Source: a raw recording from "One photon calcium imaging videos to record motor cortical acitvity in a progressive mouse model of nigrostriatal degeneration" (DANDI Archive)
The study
The authors image primary motor cortex (M1) repeatedly in freely moving MitoPark mice, which progressively lose nigrostriatal dopamine neurons, and in controls, to ask how cortical activity and skilled movement relate to declining striatal dopamine.

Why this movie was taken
It is one of many longitudinal sessions, here a control (non-parkinsonian) mouse at the 16-week age point in a reach-to-grasp session; reach times are not given. Viral CaMKII-GCaMP6f in excitatory neurons, listed as layer 5 intratelencephalic, brightens as calcium rises. M1 is seen from the side through a prism lens with a head-mounted one-photon microscope at 20 Hz. Left: fluorescence with out-of-focus glow; any blood vessels look dark. Right: same field, local dF/F minus its 25 px blur (field-wide changes removed), zeroed at each pixel's 25th percentile, -0.4% black to +5.6% white; active neurons appear as bright spots, but vessel edges can also show with motion or width changes. The excerpt covers 0-59.45 s, 171 frames, each averaging 7 raw frames (about 0.35 s), so brief events are blurred. No motion or bleaching correction was applied here; scale is not recorded; the view may be rotated or mirrored.

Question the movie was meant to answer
Which M1 neurons change their calcium signal during the session, when, and how are these changes distributed in space and time?

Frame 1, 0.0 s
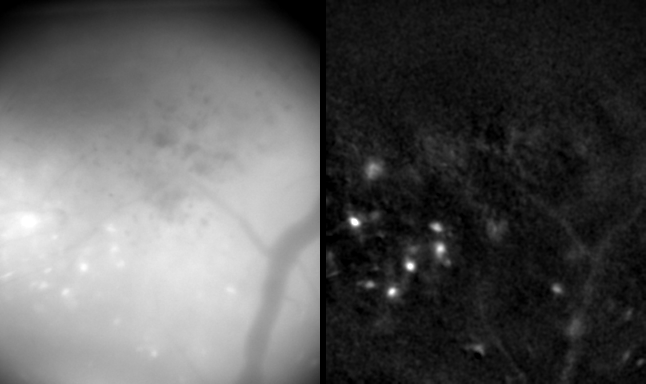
A sparse group of M1 excitatory neurons is already active as the excerpt opens. About half a dozen compact, cell-body-sized spots stand well above their own baselines, clustered in the brightly fluorescent tissue away from the large vessel, with another near that vessel and a few weaker ones elsewhere. Most of the labelled tissue shows no such rise, though silent or weakly expressing cells would be invisible here.

These cells are listed as layer 5 intratelencephalic neurons, which in other work project to cortex and striatum in both hemispheres. When they spike, voltage-gated channels admit calcium, which binds GCaMP6f and brightens the soma; extrusion and buffering then bring it down over roughly a second or less after a short burst. A spot that persists for several seconds would therefore suggest repeated firing. The broader, hazier patches are probably deeper, out-of-focus cells or neuropil. The branching vessel is dark because blood absorbs light; its faint trace in the dF/F probably reflects movement or diameter change, not neuronal calcium.

This control mouse, with its dopamine supply presumably intact, provides the reference for MitoPark animals. The question is which neurons take turns or fire together, but without reach times, activity cannot be tied to a movement.

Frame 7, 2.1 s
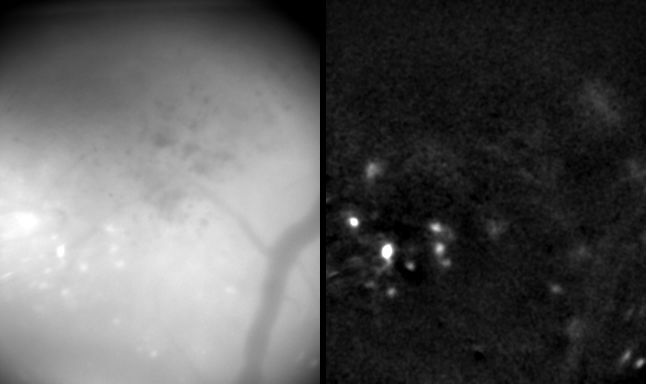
One neuron in the cluster has begun a strong calcium rise while close neighbours wind down, so activity is passing among individual cells rather than rising across the group. The newly active cell is barely detectable at 0.3 s, clear by 0.7 s, and still climbing at 2.1 s, when it is the brightest soma. GCaMP6f responds to single spikes within about a tenth of a second in other work, so a climb of more than a second probably means continued firing, with calcium entering faster than pumps and exchangers clear it.

Two nearby somata, bright at the start, fade gradually over the same interval, both falling to half or less of their opening dF/F signal by 2.1 s; both have probably slowed or stopped firing. Blur subtraction beside the new bright cell could exaggerate this, but they also dim in the raw fluorescence. The outermost cell and the adjacent pair stay elevated throughout, consistent with repeated firing. This overlap does not show that one neuron inhibits another.

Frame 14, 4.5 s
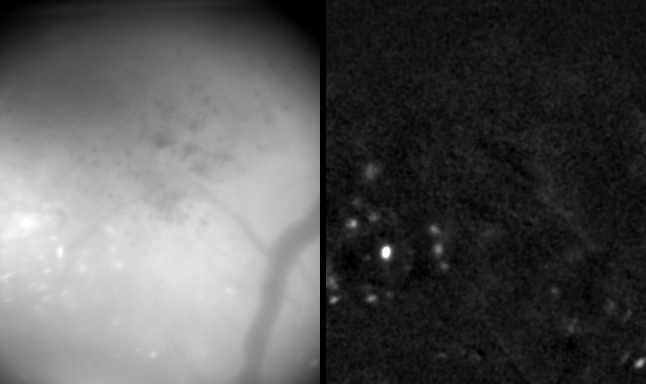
The active group is changing membership while its brightest neuron stays loaded with calcium. That soma remains near or above the top of the dF/F scale through 4.5 s, so its true peak is hidden, but its footprint shrinks and it looks weaker in the raw fluorescence too, suggesting that firing is easing rather than stopping. At 2.1-2.4 s, fine branches beside its base also stand out, then fade by 3.5 s; they are probably its dendrites, where calcium can clear faster than in the larger soma, although crossing neurites are possible.

The outermost neuron and the adjacent pair decline gradually. Meanwhile a small neuron near the outermost one appears by 3.5 s and largely fades by 4.5 s, as signal rises at the field's edge with a thin neurite visible at 3.5-3.8 s. Two further weak spots emerge by 4.5 s. Such staggered onsets favour separate bouts of firing over one shared event, though tissue movement could contribute to the linear signal.

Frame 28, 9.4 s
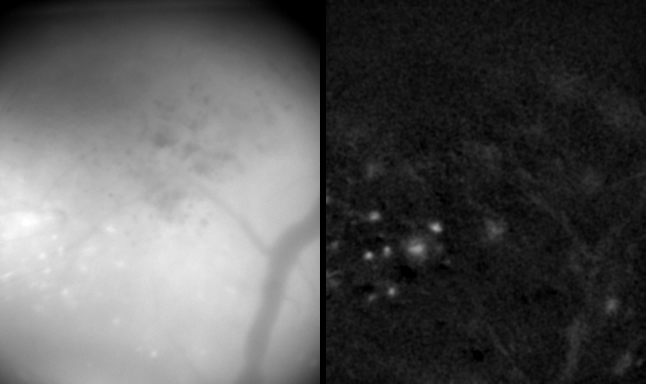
Activity keeps passing from neuron to neuron: the formerly dominant cell winds down as others take over in staggered bouts. Its soma still saturates the dF/F scale at 5.2 s, then dims steadily to a weak spot by 9.4 s. That decline is far slower than GCaMP6f's usual decay after a brief burst, so its firing probably tapered off. Its immediate neighbour rises from faint at 5.2 s to very bright at 6.3 s, then declines alongside it. A hazier cell farther off also peaks near 6.3 s, while another below the pair is strongest around 7.7 s.

One neuron appears to fire in separate bouts: a member of the fading adjacent group is weak at 7.7 s but bright again by 8.7 s. Beside it, a broad signal emerges at 7.7 s and grows a brighter core by 9.4 s, probably a deeper, out-of-focus soma, perhaps with nearby neurites. The faint vessel outlines at 7.0 and 9.4 s are more likely movement or diameter change than firing.

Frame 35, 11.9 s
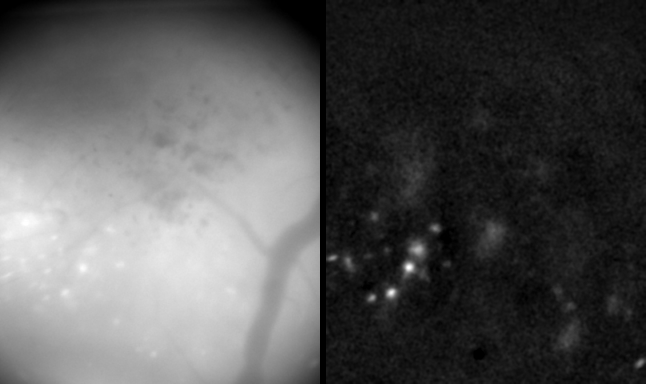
A new group of neurons has come on within about a second, more closely timed than the earlier handovers. One low cell in the cluster leads, rising by 10.5 s and staying bright at 11.2 s before easing. Its neighbour, which had faded to almost nothing by 10.5 s, climbs again to become very bright at 11.9 s. A soma just below the hazy cell is at or below baseline until 10.5 s, emerges by 11.2 s and is among the brightest at 11.9 s. A cell at the field's edge flares by 11.2 s and soon weakens.

Diffuse patches strengthen over the same period, one beyond the cluster and one near the vessel, probably from out-of-focus cells or neuropil. Shared input could recruit these cells together, but the vessel outline flips from bright to dark between 10.1 and 11.2 s, so movement or blood flow may contribute to the haze. The two compact late risers also brighten in raw fluorescence, supporting real calcium entry.

The hazy cell stays elevated throughout, consistent with continued firing, while the small pair beside it fades.

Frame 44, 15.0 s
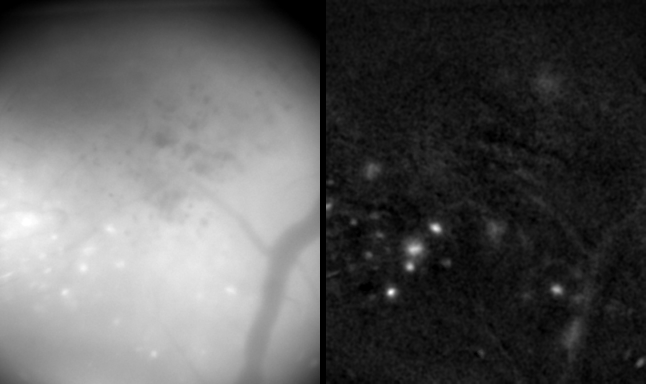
The group recruited just before this is breaking up into individual time courses, while activity now includes a neuron near the large vessel and, briefly, an isolated one low in the field. In the cluster, the earlier low leader fades by 12.9 s; its neighbour saturates the dF/F scale around 12.6-13.3 s, then eases. The soma below the hazy cell weakens overall, whereas the cell above climbs from weak at 11.9 s to among the brightest by 14.7-15.0 s. The hazy cell stays elevated. These near neighbours therefore probably start and stop firing independently, even if some input is shared.

The compact neuron beside the vessel is faint at 12.2 s, bright by 13.3 s and stays so, consistent with repeated firing; it also brightens in raw fluorescence. The isolated lowest neuron rises from 12.6 s, peaks near 13.3 s with short processes beside it, and fades over about two seconds, with raw brightening too, as expected after a short burst. A smaller cluster cell shows only a brief rise near 13.7 s. Two diffuse sources, one clear by 14.0 s and a farther one by 14.7 s, are probably out-of-focus cells or neuropil.

Vessel outlines and fine streaks at 13.3 and 15.0 s suggest tissue movement, so weak signals there are uncertain, but the isolated neuron's rise starts before the first shift and outlasts it.

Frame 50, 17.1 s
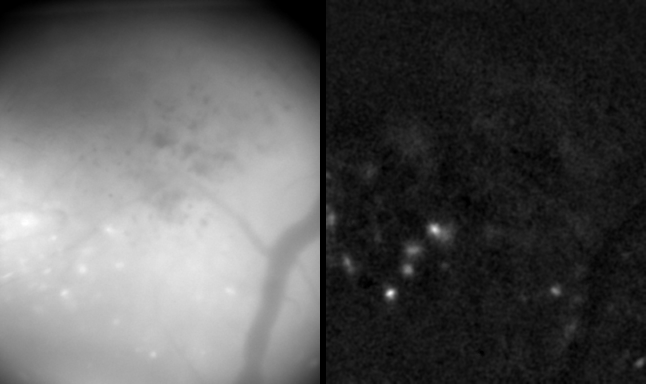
The active group is thinning to a short row of cluster neurons, each on its own time course. The cell above the hazy soma holds its calcium near the top of the scale through 16.8 s, so it is probably still firing. The hazy soma loses signal steadily from about 15.4 s, while the soma just below it strengthens slightly to 16.4 s before easing. The lowest bright neuron sags by 16.1-16.4 s, then rebounds strongly at 17.1 s, which fits a pause and a fresh burst better than one slow decay.

New signals join: a hazy source beside the upper cell builds from about 16.4 s and is clear at 17.1 s, probably a deeper neuron or that cell's own dendrites. An elongated one near the field's edge emerges over the same time. The neuron by the large vessel winds down.

The diffuse sources also fade, but the vessel turns from bright to dark and the streaks vanish by about 16 s, so tissue movement may account for part of that loss.

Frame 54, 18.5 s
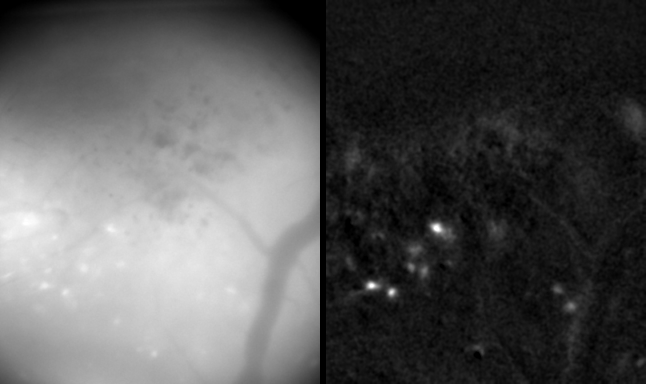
A neighbour of the lowest bright neuron now starts its own bout as that cell passes its peak, so firing is again staggered between adjacent cells. The newcomer is undetectable at 17.1 s, faint at 17.5 s and near the top of the dF/F scale by 18.5 s. It also brightens in the raw fluorescence, and its second-long climb suggests repeated spikes outpacing calcium clearance. A thin process leading away from it lights up from the start, probably its dendrite. The lowest neuron peaks around 17.5-17.8 s, then eases.

Farther along the row, the soma below the hazy cell fades while a cell right beside it emerges from 17.8 s. The upper cell strengthens again, so its firing probably continues.

Near the large vessel, the earlier neuron fades as a second compact spot grows from 17.5 s. That spot is less certain: it adjoins a vessel-edge streak, and by 18.5 s the vessel outlines and mottled texture indicate slight tissue movement, which may also feed the new diffuse patches.

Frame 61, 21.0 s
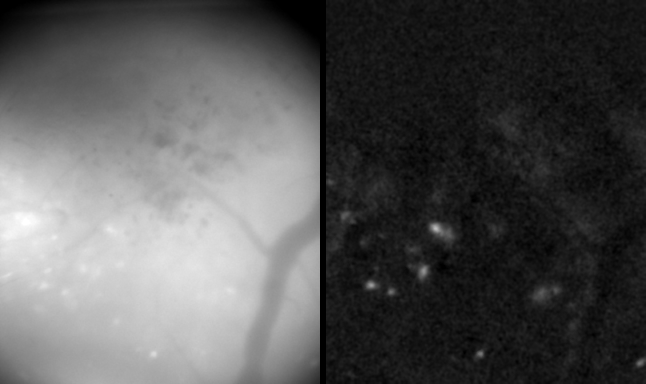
The low pair of cluster neurons is winding down together while activity restarts in other cells. The newcomer peaks near 18.9 s, then declines over about two seconds; the process leading from it is nearly gone by 19.6 s, while the soma stays visible. That fits faster calcium clearance in a thin dendrite than in the larger cell body. The upper cell holds near the top of the dF/F scale to about 19.2 s, then eases, its hazy companion fading less.

Of the two somata below the hazy cell, one fades steadily, whereas the other dips at 19.6 s and rebounds by 20.3-20.6 s, suggesting a fresh burst. Two sources near the field's edge take brief turns, from 19.2 s and 20.3 s.

By the large vessel, the compact pair weakens and a diffuse source grows from 20.6 s, probably an out-of-focus cell. The isolated lowest neuron, below its baseline until 19.6 s, returns as a compact spot at 20.3-20.6 s. It brightens in the raw fluorescence while the tissue is still, so this is probably a second short burst rather than displacement.

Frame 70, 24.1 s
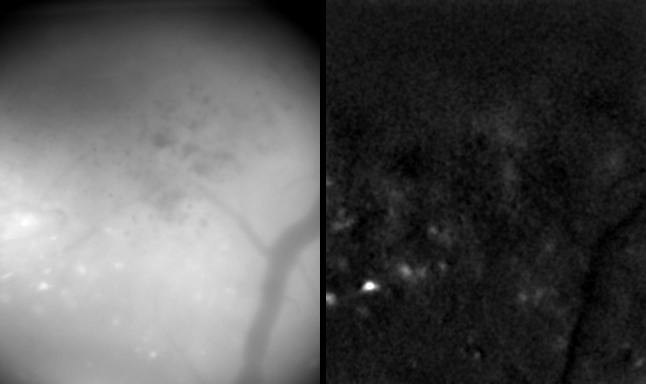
Activity switches back on in the low part of the cluster as the cells that dominated earlier lose calcium. One member of the fading low pair is weak at 23.1 s, then at or near the top of the dF/F scale by 23.8-24.1 s. Its partner continues to fade, so this is probably a fresh burst in a single neuron. It also brightens in the raw fluorescence, and a thin process beside it, probably a dendrite, lights up.

The upper cell and its hazy companion dim steadily, as expected when firing tapers off. The soma below them weakens while new spots appear on either side by 23.8 s, one strengthening by 24.1 s. Near the field's edge, a small group flares around 22.0-22.4 s, then fades, while a lower source stays bright from 23.1 s.

Paired bright-dark edges across the tissue at 21.7-22.4 s indicate movement, making that flare less certain; the later burst follows once they subside. The sources near the large vessel fade.

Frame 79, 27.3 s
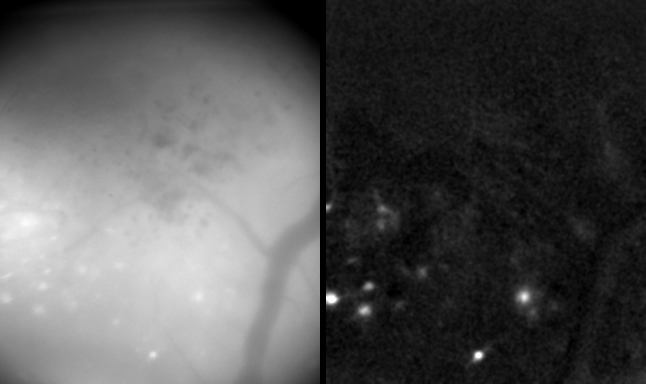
Activity shifts from the low cluster cell to neurons spread more widely across the field, with onsets spanning about two seconds. The low cell declines gradually after 24.5 s, while its elongated neighbour appears abruptly at 25.2 s and then fades, as expected after a short burst. The neuron toward the large vessel instead climbs steadily from 24.5 s to 27.3 s, with a hazy surround and raw brightening. Its calcium entry has probably outpaced clearance through sustained firing.

A second wave follows. The cell at the field's edge jumps to the top of the dF/F scale by 26.6 s, and another just below the low cell strengthens to 27.3 s. The isolated lowest neuron emerges by 26.2 s and is near saturation by 27.3 s, with short processes beside it. It is much brighter than in its two earlier short bouts, so it is probably firing more strongly now.

Higher in the cluster, a compact spot appears at 25.9 s and fades. By 27.3 s a branched, hazier patch occupies that area, perhaps neurites or a deeper cell.

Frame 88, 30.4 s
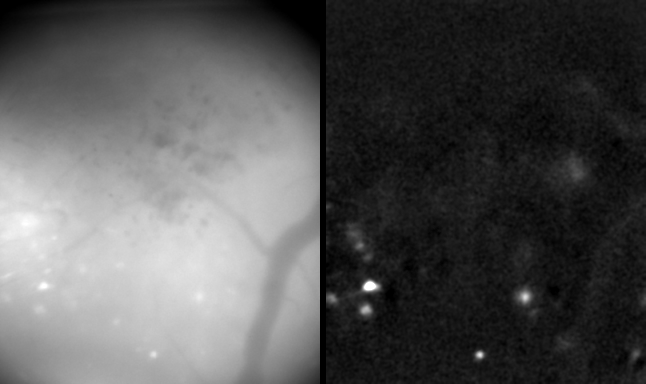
One neuron in the low part of the cluster starts a fresh, strong bout while most of the previous wave winds down. It is the low cell that dominated at 24 s. Its soma is still weak at 28.7 s, reaches the top of the dF/F scale by 29.1-29.4 s and keeps climbing in the raw fluorescence until about 30.1 s, so repeated spikes have probably reloaded it with calcium. A thin process running toward the field's edge lights up alongside, probably its dendrite, though a crossing neurite is possible.

The edge cell starts to fade near 28 s and is down to about half the scale by 30.1 s. The cell just below the low cell and the neuron toward the large vessel also decline over seconds, which suggests tapering firing. The isolated lowest neuron gets a small raw boost near 28.7 s, hidden in the saturated dF/F, before it too declines.

Higher up, the branched patch fades as a compact spot beside it emerges, peaking near 29.4 s. Vessel edges at 28.3 s indicate movement, but the spot outlasts it. A diffuse source builds above the vessel's side branch from 29.4 s, probably out-of-focus cells or neuropil.

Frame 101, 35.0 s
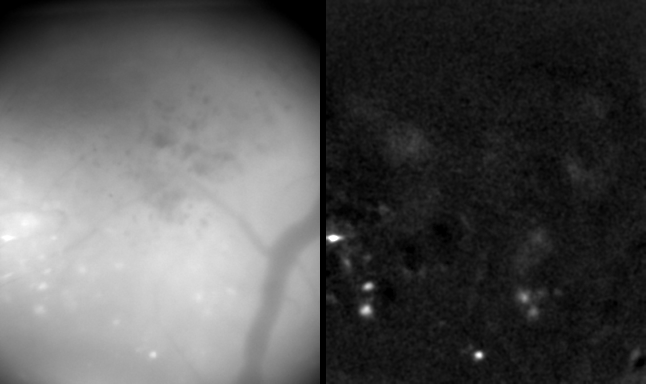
The low cluster's activity passes to the cell just below it, and then a neuron at the field's edge starts a strong bout. The low cell dims gradually from 30.4 s, while the cell below climbs past the top of the dF/F scale by 31.1-31.8 s, then eases slowly, as expected if firing tapers. Just above them, the cell that flared beside the first dominant neuron returns briefly, peaking at 31.5 s. A small spot flickers on between the lower two near 33.6 s. The edge neuron, beside the brightest tissue, is faint at 33.6 s, compact by 34.3 s and saturated by 35.0 s. It brightens in the raw fluorescence too; its elongated shape may include a proximal dendrite.

The neuron toward the large vessel fades as an immediate neighbour rises to match it by 32.9 s, another staggered handover. The isolated lowest neuron falls to about half the scale by 32.2 s, then jumps back to saturation by 33.3 s and brightens in the raw fluorescence, so a fresh burst has probably reloaded it.

The diffuse source above the side branch peaks around 31.1-31.8 s and weakens, while another haze appears farther across the field by 35.0 s. The vessel brightens at 32.9 s with little tissue shift, which fits a change in its diameter or blood content; small shifts near 31.5 and 33.6 s leave the faint streaks uncertain.

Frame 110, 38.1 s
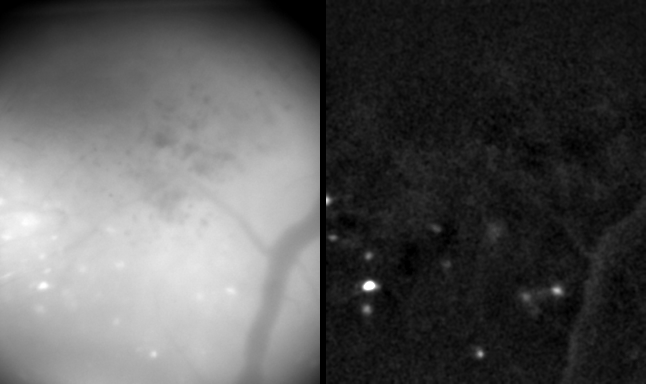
The low cell starts another strong bout while the neurons that led at 35 s wind down. Its soma, already moderately bright, nears saturation by 35.7 s and stays there to 38.1 s, with raw brightening too. Its calcium entry has probably kept pace with clearance through repeated firing, and the process toward the field's edge lights up faintly again near 37.1 s. The edge neuron, the cell below and the isolated lowest neuron decline gradually.

A second edge source appears by 35.7 s with a process running inward. The process fades by 38.1 s while the compact spot persists, as expected if a thin dendrite clears calcium faster than a soma cut off by the field's edge. Fine streaks at 36.0 s mark movement, but this signal outlasts them.

Two small mid-field neurons rise and fade nearly together, peaking around 36.4-37.1 s, perhaps from shared input. Nearer the vessel, one neuron climbs steadily as the adjacent pair dims. The vessel's brightening at 37.8-38.1 s is not neuronal firing.

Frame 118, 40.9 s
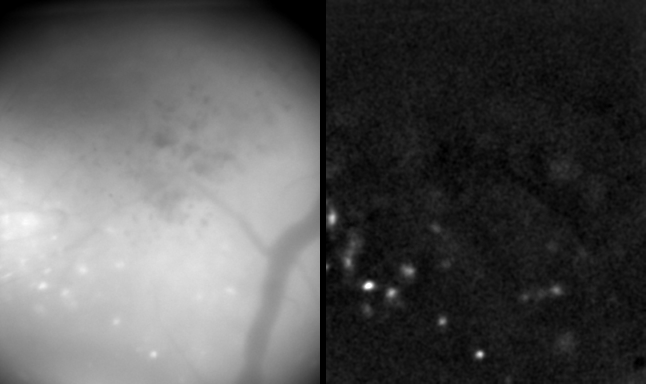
Several neurons around the persistent low cell are recruited one after another over about two seconds, but not in order of distance: its nearest neighbour comes on last. The cell diagonally above it emerges by 39.2 s, peaks around 39.9-40.2 s and eases. One toward the isolated lowest neuron follows and is clear by 40.2 s, and the cell just beside the low cell is faint until about 40.2 s and clear by 40.6 s. All three also brighten in the raw fluorescence, supporting real calcium entry. Shared input could engage them with different delays, but direct transmission cannot be inferred at this frame rate.

The low cell stays saturated with a shrinking footprint, so its firing is probably easing, while the isolated lowest neuron reaches a low near 39.2 s and rebounds sharply by 39.5 s, suggesting a new burst. Toward the field's edge, a haze from 39.2 s gives way to a branched signal with a compact lower spot, perhaps a soma with dendrites, and a separate edge source flares by 40.6 s.

Diffuse patches higher up at 39.2 s fade within about a second. They follow movement at 38.5 s, so neuropil activity is uncertain. The group near the vessel dims.

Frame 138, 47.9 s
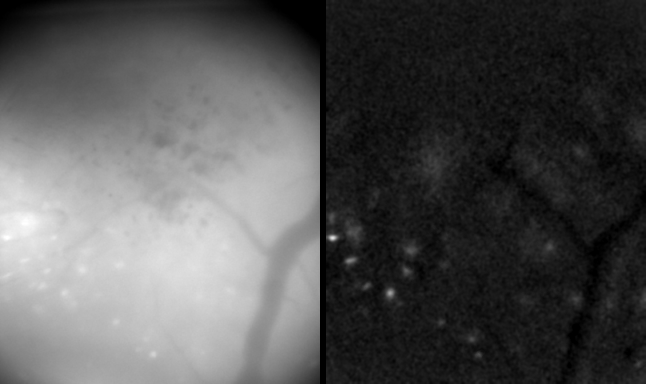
The cluster goes through another series of staggered bouts as the low cell and the isolated lowest neuron lose calcium over about seven seconds, consistent with tapering firing. Higher up, a compact soma brightens by 42.0 s with a curved haze reaching a second spot. All three fade together by about 46 s, so they may be one neuron with its dendrite, or two cells sharing input.

The cell diagonally above the low cell nearly vanishes at 43.4 s, then rebounds by 44.4 s as its hazier upper neighbour also climbs. The cell beside the low cell dips at 44.4 s but saturates at 45.5 s, suggesting a fresh burst. An edge source saturates by 44.4 s, eases to about 47.2 s and partly recovers by 47.9 s, though slight movement then could contribute. An elongated neighbour peaks near 46.9-47.2 s and is easing by 47.9 s.

A weak spot emerges above the isolated neuron from 46.9 s. The vessel's dark-bright-dark swings probably reflect movement or blood volume, so the diffuse patches higher up at 43.4 and 46.9-47.9 s remain uncertain as neuronal activity.

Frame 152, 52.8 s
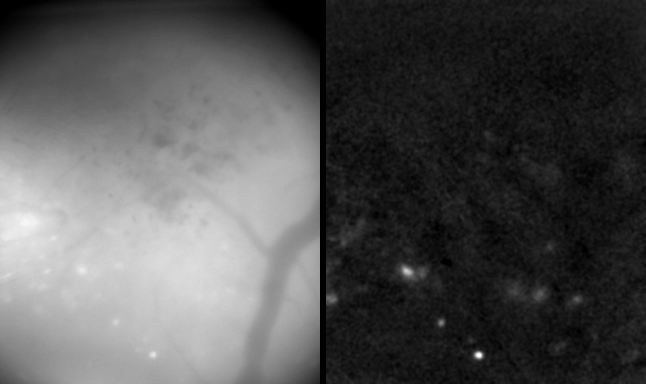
Activity consolidates from many staggered cluster cells into a few strong bouts. The isolated lowest neuron, weak at 48.6 s, saturates the dF/F scale by 49.7 s and is still near its top at 52.8 s. Its raw fluorescence, which is not capped, peaks near 50.1 s and then loses about 40% of that rise by 52.8 s, so a strong burst has probably given way to tapering firing or slow clearance. A smaller neuron between it and the cluster jumps over the same interval but then fades in dF/F. Their shared onset could reflect common input or coincidence.

An edge source and its inward process light up at 48.6 s; the process is gone by 49.7 s while the compact spot persists, consistent with a dendrite clearing calcium faster than its soma. Most other cluster cells lose signal by 51.1 s. The cell diagonally above the low cell then climbs over about a second and brightens in raw fluorescence too, with a hazier companion that may be a neighbour or its dendrite.

Toward the vessel, a small group rises by 51.1 s, dips, and returns at 52.8 s, perhaps as separate bursts, though vessel movement makes its earlier rise uncertain.

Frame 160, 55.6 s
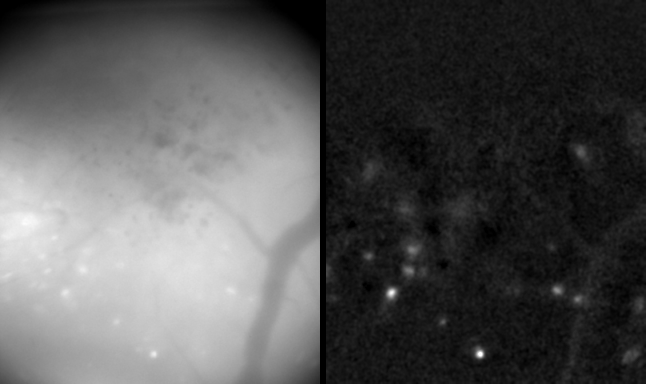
The cell just beside the low cell takes over again as the cell diagonally above winds down; the low cell itself stays silent. The diagonal cell and its companion hold their calcium to about 54.2 s, then dim together, leaving open whether they are one neuron or two. The cell beside the low cell, last dominant near 45.5 s, is faint at 54.6 s, bright by 55.3 s and near the top of the dF/F scale by 55.6 s. It brightens in raw fluorescence too, so a fresh burst has probably driven calcium in faster than it is cleared. The hazier upper neighbour starts earlier, by 54.2 s, and climbs more slowly, perhaps because it fires less intensely or lies deeper.

The isolated lowest neuron stays near the top of the scale, but its raw fluorescence steps up again near 53.6 s and then eases, so another burst has probably reloaded it. The small neuron above it fades. Several weak sources near the field's edge rise at 53.2-53.9 s and are gone by 55.3 s.

Toward the vessel, the hazy members fade, one compact neuron persists and a neighbour joins by 55.3 s, also brightening in the raw fluorescence. Vessel edges appear at 55.6 s, so the new diffuse patches higher up may partly reflect movement or a vessel change.

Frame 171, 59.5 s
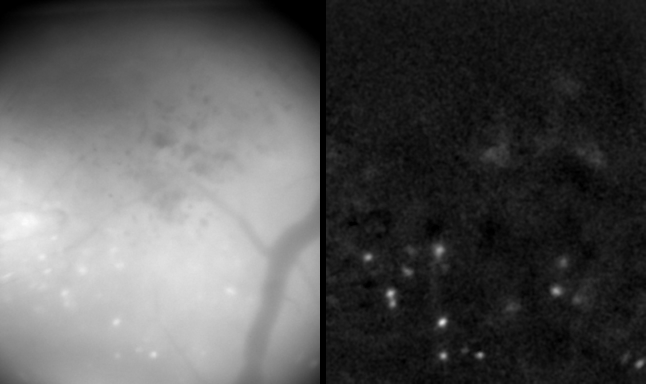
The excerpt closes with another staggered series of bouts. The cell that flared beside the first dominant neuron at 6.3 s returns, jumping from weak at 55.6 s to saturated by 56.0 s, then declining over about three seconds. The neuron that led at 55.6 s eases, then reloads by 58.1 s as the cell just below it rises; both brighten in raw fluorescence and then fade, so brief shared input is possible. The original low cell stays silent.

As that pair fades, a soma farther along the row, one of the adjacent pair active at the opening, emerges at 58.8 s with a faint process running toward the small neuron above the isolated one. That small neuron then nears saturation by 59.5 s, also brightening in the raw fluorescence. The process is probably a dendrite, but it does not show that the two cells are connected. Another spot appears beside the isolated lowest neuron, which is finally losing calcium.

Toward the vessel, the compact neuron that joined at 55.3 s peaks near 56.7 s and persists while a neighbour joins. Streaks at 58.1 s mark movement, leaving the diffuse patches higher up uncertain.

Over the minute, a small set of cells fired in repeated, mostly staggered bouts, without reach times to link them to movement.

